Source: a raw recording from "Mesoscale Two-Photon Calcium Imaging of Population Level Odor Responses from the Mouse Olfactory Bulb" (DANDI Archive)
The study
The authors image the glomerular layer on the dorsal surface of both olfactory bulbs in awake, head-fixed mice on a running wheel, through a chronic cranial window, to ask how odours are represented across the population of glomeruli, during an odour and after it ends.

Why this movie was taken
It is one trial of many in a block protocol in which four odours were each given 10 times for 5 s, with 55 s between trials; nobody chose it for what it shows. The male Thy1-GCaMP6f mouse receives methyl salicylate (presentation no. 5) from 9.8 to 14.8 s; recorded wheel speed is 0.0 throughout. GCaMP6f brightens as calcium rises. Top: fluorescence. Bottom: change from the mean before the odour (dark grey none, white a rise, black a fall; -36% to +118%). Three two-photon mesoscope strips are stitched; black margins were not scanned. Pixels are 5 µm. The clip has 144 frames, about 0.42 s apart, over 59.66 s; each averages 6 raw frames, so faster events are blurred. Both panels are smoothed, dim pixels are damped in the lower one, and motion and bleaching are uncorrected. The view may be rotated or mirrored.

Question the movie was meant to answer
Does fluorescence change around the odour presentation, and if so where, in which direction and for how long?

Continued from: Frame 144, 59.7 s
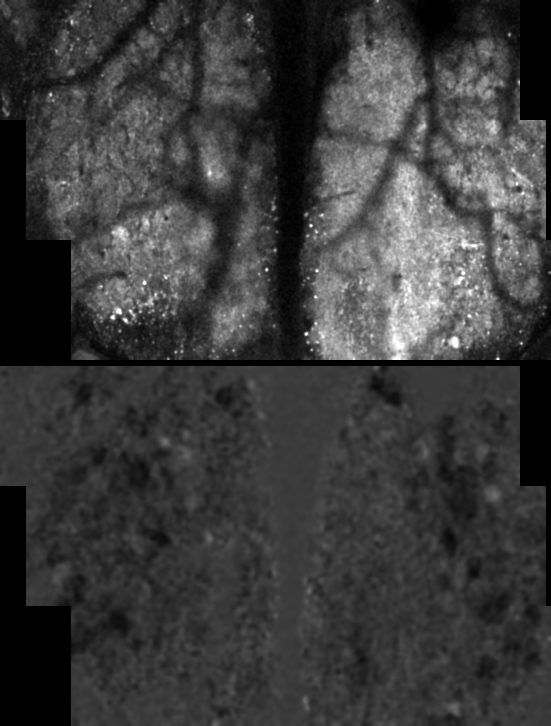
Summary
Mitral and tufted cells, the probable main source of the GCaMP6f signal, receive odour input through tufts packed into glomeruli, where interneurons shape their output. Before methyl salicylate, lateral glomeruli in both bulbs already swung together within seconds, dipping at 6.3 and 8.3 to 8.8 s and peaking at 7.1 s. From 10.0 to 10.4 s, within the first second of odour, a few discrete glomeruli in each bulb rose well beyond those swings, including a roughly mirrored midline pair, and the strongest stayed high to the end of the stimulus. At least five others, spread over both bulbs, fell and stayed below baseline throughout. By 15.4 s the excited glomeruli had lost most of their signal and the clearest suppressed ones had flipped above baseline. A broad rise followed, spread to medial tissue, peaked near 19 s and ended by about 25 s, with selective alternation inside it. Shared swings and mixed-sign patterns then recurred, with a broad low state at 46.7–49.2 s. A fluctuating sniff or arousal drive, filtered by local circuitry, probably explains much of this.

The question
Yes for the odour itself; partly for afterwards. Fluorescence rises in a few discrete glomeruli of both bulbs, mostly lateral plus the midline pair, by about 40 to 105% in the strongest, from 10.0–10.4 s to about 15 s. It falls in a smaller lateral set, by up to a third or more, from 10.0 to 15.0 s. Those glomeruli also dip without odour, but the two clearest never stayed low as long as through the stimulus. In another methyl salicylate trial of this mouse, glomeruli at matching positions were again excited, or held low and rebounding within about a second of offset, though the low ones were already low when the odour began. The broad elevation from 15.9 to about 25 s exceeds every other swing here, but the midline edge shifted with it and it did not recur in that second trial, so a long after-response is unresolved. The strongest responder was later low, perhaps a slow after-depression, but it was also low early in the trial. Uncorrected movement and bleaching limit the answer.

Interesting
1. Lateral glomeruli of both bulbs rise and fall almost in unison without odour, before it and late in the trial. Sniffing drives such shared activity in other awake mice (PMC3610170). I am confident of the co-fluctuation, less of its neural size, because midline movement accompanies some swings. Motion-corrected imaging with sniff and pupil recording, then naris block, would test it.

2. Suppressed glomeruli flip from low to high at 15.4 s, before the broad rise. This could be release from interneuron inhibition, or return of receptor-neuron glutamate, since suppressed output-cell calcium elsewhere nearly always came with reduced glutamate (PMC8059884). Confidence is high for the timing and low for the mechanism. Imaging glutamate and calcium together, then silencing short-axon cells, would test it.

3. A midline-facing glomerulus in each bulb responded together at roughly mirrored positions, and did so again in the second trial. They may share a receptor. Confidence is good for the shared response and low for receptor identity. Matching their responses across many odours, then using receptor-tagged mice, would test it.

